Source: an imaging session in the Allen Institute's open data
# Somatostatin cells in visual cortex surge to a film and sometimes fall silent together

For an hour, 15 inhibitory neurons in one mouse's primary visual cortex gave mostly faint answers to flashed photographs. Then a film began, and the typical cell's best scene drove it about seven times higher, on average, than its best photograph had. The cells followed the film closely, each with its own favoured scenes. Yet on two of ten showings, during the scene that usually drove them hardest, they all went silent for up to two seconds. The eye was open and still moving with the film.

In this patch of cortex, what each cell responds to is partly its own affair. Whether it responds at a given moment of the film is largely shared with its neighbours.

## The cells and the experiment

Somatostatin-expressing (Sst) interneurons provide feedback inhibition. They collect excitation from nearby pyramidal cells and inhibit pyramidal dendrites in return. Their input synapses facilitate, growing stronger during a train of spikes, so they respond best when the surrounding network is persistently active (reviewed in Int J Mol Sci 2019, PMC6627222). They prefer high contrast, and they exchange inhibition with another class, the VIP interneurons, which prefer low contrast (eLife 2020, PMC7591255).

The cells here lay 275 micrometres deep, around lower layer 2/3, in an adult male mouse from the Allen Institute's Visual Behavior project. They carried the calcium indicator GCaMP6f and were imaged 31 times a second. Several were dim or irregular in outline and could be branches or out-of-focus cells. Activity is given as the percentage rise in fluorescence, an indirect measure of firing that understates activity in dim cells.

The mouse saw five minutes of grey screen, an hour of flashed pictures, five more minutes of grey, and ten showings of a 30-second film. Each flash lasted a quarter of a second and was followed by half a second of grey. One picture repeated until it changed to another, and licking after a change earned water. About 4% of flashes were omitted. The eight pictures were fairly new, having appeared in only two earlier sessions.

The mouse barely did the task. It answered 7 of 28 changes in the first ten minutes and 4 of 267 thereafter, and it ran during only 14% of flashes. What follows therefore describes cortex in a mostly still, disengaged animal. All measurements come from this one session, and work by others is cited where it is used.

## Most flashes use a small part of the cells' range

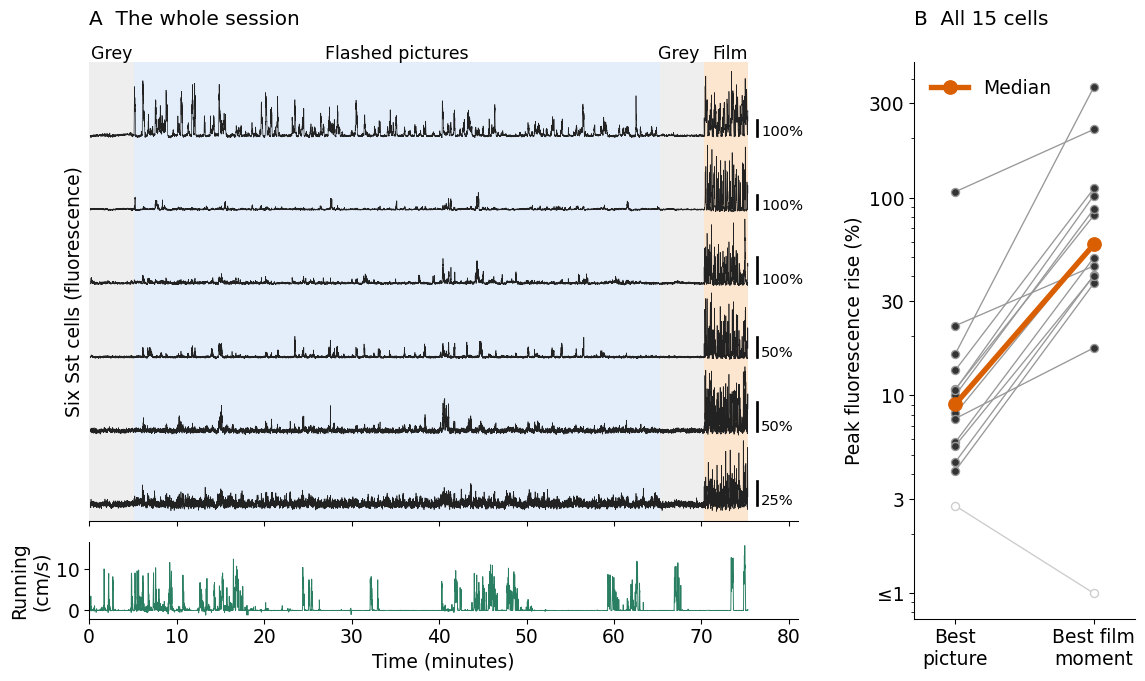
The figure shows six cells through the whole session (A) and the average peaks of all 15 (B). The median cell rose 9% to its best picture and 58% at its best moment in the film, with that moment chosen from other showings. Fourteen cells peaked higher in the film, by factors of 2 to 22, and the median factor across all 15 was 7.5. Only one cell answered a picture with a really large average signal, 107%. Rare flashes did far better than average, so a cell's single largest film response was typically only twice its largest flash response.

Arousal does not close the gap. The film values come from the eight showings in which the mouse sat still, and they were still 4.5 times the picture responses obtained while it ran or licked. They were 4.7 times the picture responses of the first ten minutes, so an hour of habituation is not the explanation either. Glow from the surrounding mesh of labelled fibres, the neuropil, is not the source: removing all of it raised the factor to 9.3.

Part of the difference is simply time on the screen. Averaged over its whole length, the film produced 2.9 times the activity of a run of the best picture, and a picture is visible for one third of the time. The film's very first onset evoked about as much as a good flash. So an ordinary second of film is about as effective as the best picture, and the large peaks come in particular scenes.

Facilitating synapses are one possible reason. A brief flash may end just as they gain strength, whereas a moving scene keeps pyramidal cells firing. Motion, content and familiarity also differed between film and pictures, and a film offers many more chances to suit a cell. The indicator itself exaggerates bursts, so the ratio of spikes is probably smaller than the ratio of fluorescence.

## Scene preferences are local, but fluctuations span the field

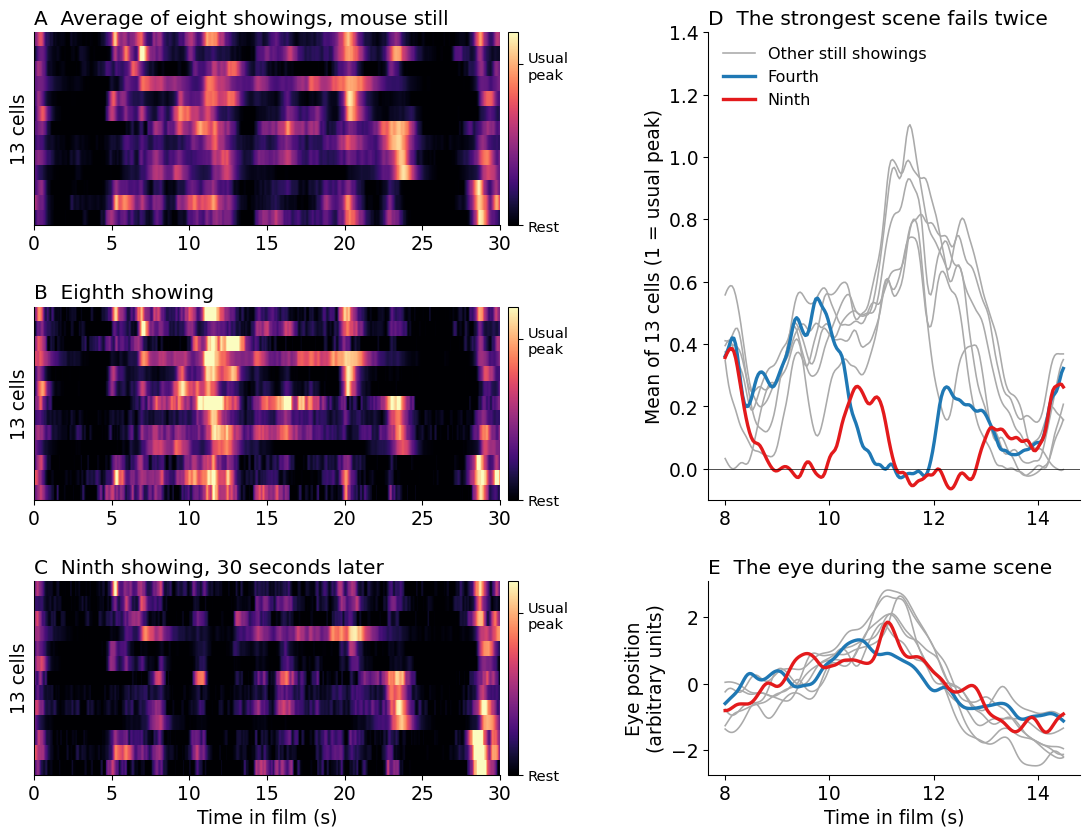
Thirteen cells were driven strongly by the film even when the mouse was still. Their average responses appear in panel A. Each traced much the same course on every showing, with a mean correlation of 0.69 between showings. Misaligned showings never exceeded 0.19. The group rested through two fixed stretches, from about 1.2 to 4.6 seconds and from 24.7 to 27.7 seconds. Outside these lulls the cells peaked at different moments, near 5, 7, 13, 20, 24 and 29 seconds.

Neighbours liked similar scenes. The average responses of cells less than about 150 micrometres apart correlated at 0.46, against 0.28 for cells more than 250 micrometres apart (p < 0.001 for the decline with distance). This is expected if each cell pools pyramidal cells around it, and so inherits a slightly different part of the visual field.

Departures from the average behaved differently. When one cell gave more or less than usual to a scene, the others did the same, with a mean pairwise correlation of 0.59. Distance made little difference: near pairs correlated at 0.58 and far pairs at 0.61. One common fluctuation carried 62% of the variation between showings.

The correlation remained 0.46 with all neuropil signal removed, and 0.54 after allowing for pupil size, gaze, brain movement and gradual drift. Some influence at least 300 micrometres wide therefore raises and lowers these cells as a group. Shared excitation is the simplest candidate. Sst cells are also electrically coupled to one another (PMC6627222), which could help.

## The whole group can drop out in mid-scene

At its extreme, the shared fluctuation became silence (panels B to D). A scene about 11.5 seconds into the film normally drove the 13 cells to between 67% and 126% of their usual peaks, averaged across cells, the highest value coming during a run. On the fourth and ninth showings the same average was zero. The silences lasted 1.6 and 2.0 seconds and involved all 13 cells. The neuropil fell to its resting level too, which suggests that many Sst cells outside the focal plane took part. Later scenes in the same showings drove the cells again.

Shorter dropouts were more common. On 13 occasions in all, the group stayed below 30% of its usual response to an effective scene for at least 0.3 seconds. These episodes lasted a median of 0.5 seconds and took up about 5% of the time in which the cells were normally active. Recombining the cells from different showings produced at most one such episode in each of 1,000 attempts. The cells were failing together, although the dropouts could be either a distinct state or the bottom of a continuous range.

The two long silences had no obvious outside cause. The film played without a timing fault, the mouse did not run or blink, and the brain image held steady. The eye made its usual slow excursion with the scene (panel E), correlating at 0.86 and 0.90 with other showings, though at about 55% and 70% of the usual size. Visual motion was evidently still reaching the brain.

The pupil gives a weak clue. It was 7 to 8% narrower than usual in the two long silences, largely because it was narrow throughout those showings, and narrower than usual in 10 of the 12 dropouts that occurred at rest. One brief dropout came early in a run, so low arousal cannot be the whole account.

My guess is that the cortex slipped briefly into an idling rhythm. Visual cortex in awake, immobile mice often enters bouts of oscillation at 3 to 6 cycles a second, although visual stimulation blocked them in one study (Neuron 2019, PMC6367010). In another, brief stimuli could evoke them, each cycle depolarised and then hyperpolarised the pyramidal population, and bouts lasted a median of 0.54 to 0.70 seconds (Commun Biol 2026, PMC12894671). Chopped excitation would be a poor drive for cells that need sustained input. The shorter dropouts lasted about as long, but no electrical recording was made here. A burst of inhibition from VIP cells could also produce the silence.

## The cells partly agree about which pictures matter

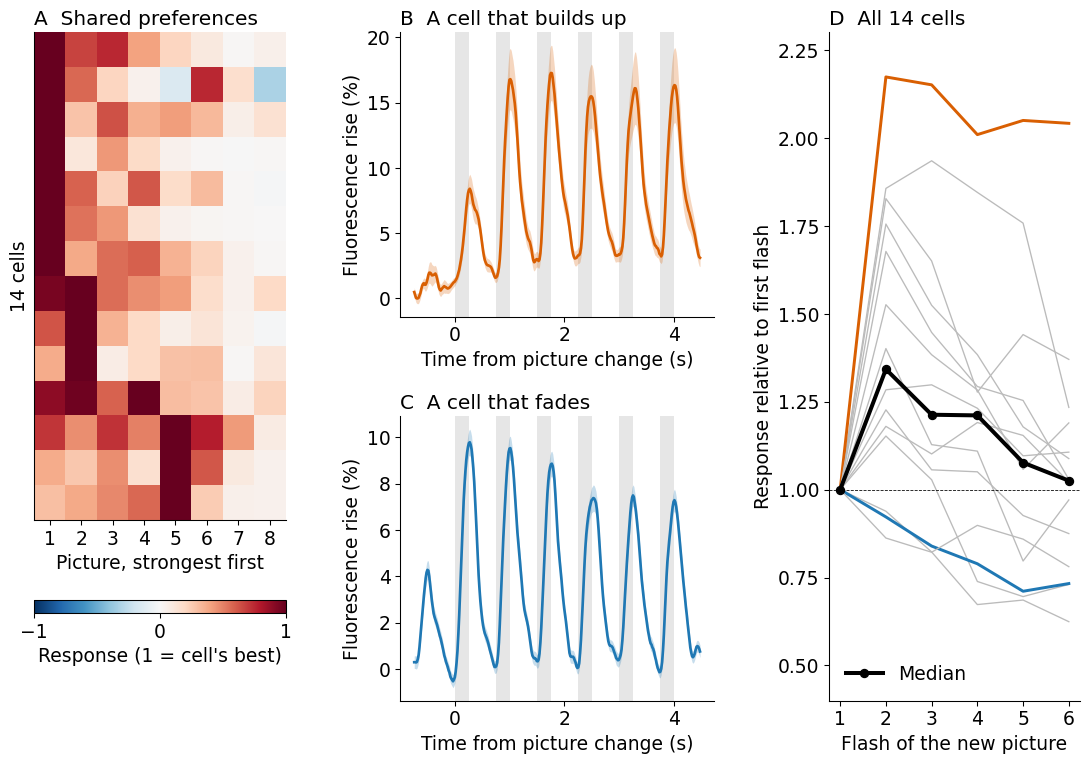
Picture responses were small but prompt, beginning about 85 milliseconds after onset and peaking near 250 milliseconds. Fourteen cells distinguished among the pictures beyond anything the neuropil could explain. Their preferences held between the two halves of the hour, with a median correlation near 0.85. The population's response to a single flash identified the picture 52% of the time on held-out flashes, where chance is 12.5%.

The preferences overlapped (panel A). One picture was the favourite of 7 of the 14 cells and drove the group to 80% of each cell's best response. Two others managed only 4% and 7%. Three cells broke ranks and favoured a picture that most of the rest answered weakly. Shared glow may inflate the agreement: removing all neuropil lowered the mean correlation between cells' preferences from 0.49 to 0.28.

Sst activity at this spot thus varied more than tenfold among pictures matched for overall brightness. Cells that pool many pyramidal neighbours should average away fine preferences and report how strongly their part of the image excites the cortex. The two ineffective pictures may have had little contrast there. That remains a guess, because the pictures were not available for inspection and receptive fields were not mapped.

## Most cells answer a picture more strongly on its second flash

Cortical responses commonly shrink when a stimulus repeats. These cells mostly did the opposite at first (panels B to D, with flashes shaded). Across 235 picture changes, 11 of the 14 cells responded more to the second flash of an effective picture than to the first, six of them significantly. The median increase was 34% (95% interval 19 to 50%), after allowing for calcium left over from the preceding flash. By the sixth flash the median response was back near its starting size.

The cells differed in what happened next. Over the fifth and sixth flashes three stayed elevated, at 1.4 to 2.1 times their first response, while three faded to about 0.7. These differences were fairly consistent: the ranking of cells from fading to building correlated at about 0.7 between alternate picture changes. The same picture could double the response of one cell over repeats while another cell's response fell by more than a quarter.

A change might rouse the mouse just in time for the second flash. However, the increase was 30 to 40% when the mouse neither licked nor ran, and 27% when its pupil did not widen, so arousal is not required.

Recent activity seems to prime the response. The increase was only about 17% when the previous picture had also driven the cell, and a flash that followed an omission evoked about 15% less than usual. Lingering facilitation of the inputs could do this, although half a second of grey is a long gap to bridge. So could the indicator, which brightens more steeply when calcium is already raised, so the gain in spikes is uncertain. VIP cells, which unfamiliar pictures drive in this task (eLife 2020, PMC7043888), might also hold Sst cells back on the first flash. Over days, familiarity increases Sst responses in layer 4 (J Neurosci 2021, PMC8287992), but any link to this quick rise is unknown.

## Without a stimulus there is little activity, and little suppression

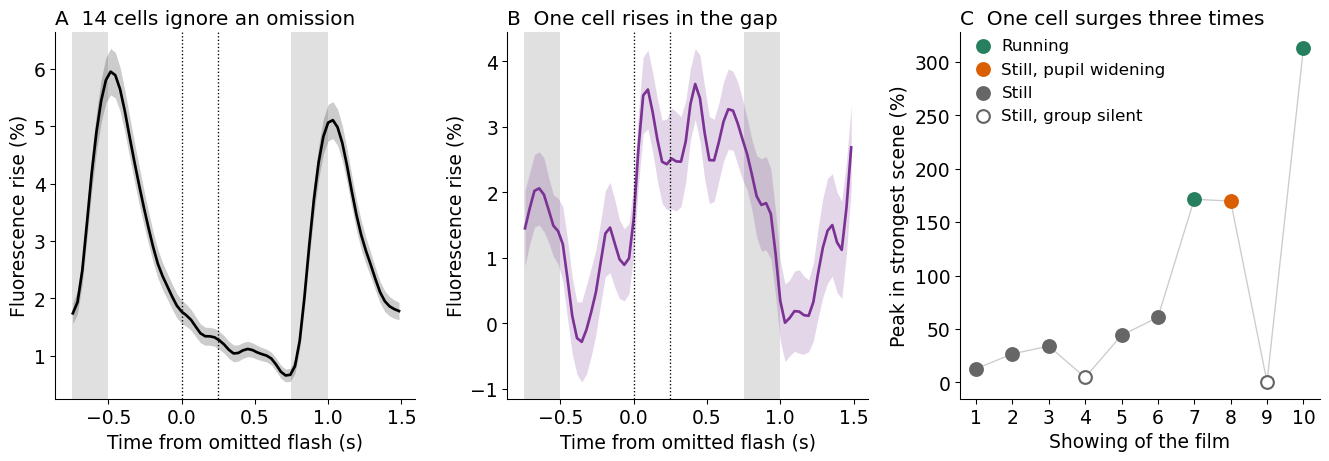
During ten minutes of grey screen, the 14 picture-selective cells produced just two calcium transients larger than 25% between them. In five minutes of film they produced 789. Pairs of cells correlated at only 0.05 to 0.10 on grey, and cells with similar visual preferences were no more alike than others. The main fluctuation they did share followed movement of the brain, so it cannot safely be read as firing. Slow, steady spiking could have gone unseen.

Endings also had little effect. No burst marked the end of the hour of flashes, and only 3 of 120 pairings of cell and picture clearly kept rising after the picture went off. Across 191 omitted flashes, 14 of the 15 cells stayed flat or went on decaying. Panel A shows their average, with dotted lines marking the missing flash. A flash rhythm repeated thousands of times was not enough to drive these cells detectably without the picture.

One cell was different. Two of the pictures pushed its fluorescence down by about 1%, although other pictures and the film excited it. During omissions it rose by 1.3%, in both halves of the hour and regardless of neuropil or brain movement. Panel B shows omissions within runs of the two suppressing pictures, though it also rose after most others. It may fire steadily at rest and be released from visually driven inhibition, which would need no prediction of the missing picture.

The fifteenth cell, which had no picture preference of its own, dimmed by about 6% during the film. This could be suppression, but it is doubtful. Its signal was very sensitive to brain movement, and visual stimulation dims even activity-independent fluorescence as blood vessels widen (eLife 2025, PMC12119086).

## Arousal goes with modestly larger responses

Picture responses were a median 38% larger during running than during quiet sitting, with increases in 13 of 14 cells (p = 0.007). Running was unevenly spread over the hour, and within each quarter the gain was a smaller 14 to 34%. In the still mouse, a wide pupil went with responses 18% larger than a narrow one, though this was weak or absent in the first and last quarters. On grey, running changed the median cell by less than 1%.

Running thus mainly amplified visual drive. Others have likewise found that it enhances Sst responses to visual stimuli (eLife 2016, PMC5030095; Neuron 2018, PMC5946730). Those studies also found that running raises Sst activity on a grey screen, though not in darkness. The typical cell here did not show that, but the mouse ran on grey for only about a minute.

One cell may depend far more on state (panel C). Its best picture raised it by only 4%, and on seven showings the film's strongest scene raised it by 0 to 60%. On the two showings when the mouse ran, that scene drove it to 170% and 311%. It also reached 168% once with the mouse still and the pupil widening sharply, so running itself was not required. The cell that dimmed during the film answered this same scene clearly only during the two runs, by 28% and 66%.

All three surges came late, however. Apart from the two group silences, the surging cell's response grew on almost every showing, and a fairly wide pupil on the first showing brought little response. Arousal and repetition therefore cannot be separated. One guess is that some Sst cells have thresholds so high that strong visual input and arousal must coincide, with acetylcholine, which depolarises them (PMC6627222), supplying the extra push.

## What this suggests about the circuit

These Sst cells behave like a feedback brake that engages steeply. It is nearly idle on a blank screen, lightly applied by a brief picture, perhaps firmer on the repeat, and strongly applied during certain moving scenes. The cells' favourite scenes depend partly on where they sit, but their strength rises and falls together.

If their calcium reflects their output, pyramidal dendrites across this patch can receive intense Sst inhibition on one viewing of a scene and almost none half a minute later. Recording pyramidal cells at the same time would show whether those moments are windows of disinhibition or pauses of the entire local circuit. Fifteen cells and ten showings in one disengaged mouse establish that the silences happen, but not how common they are in other animals.

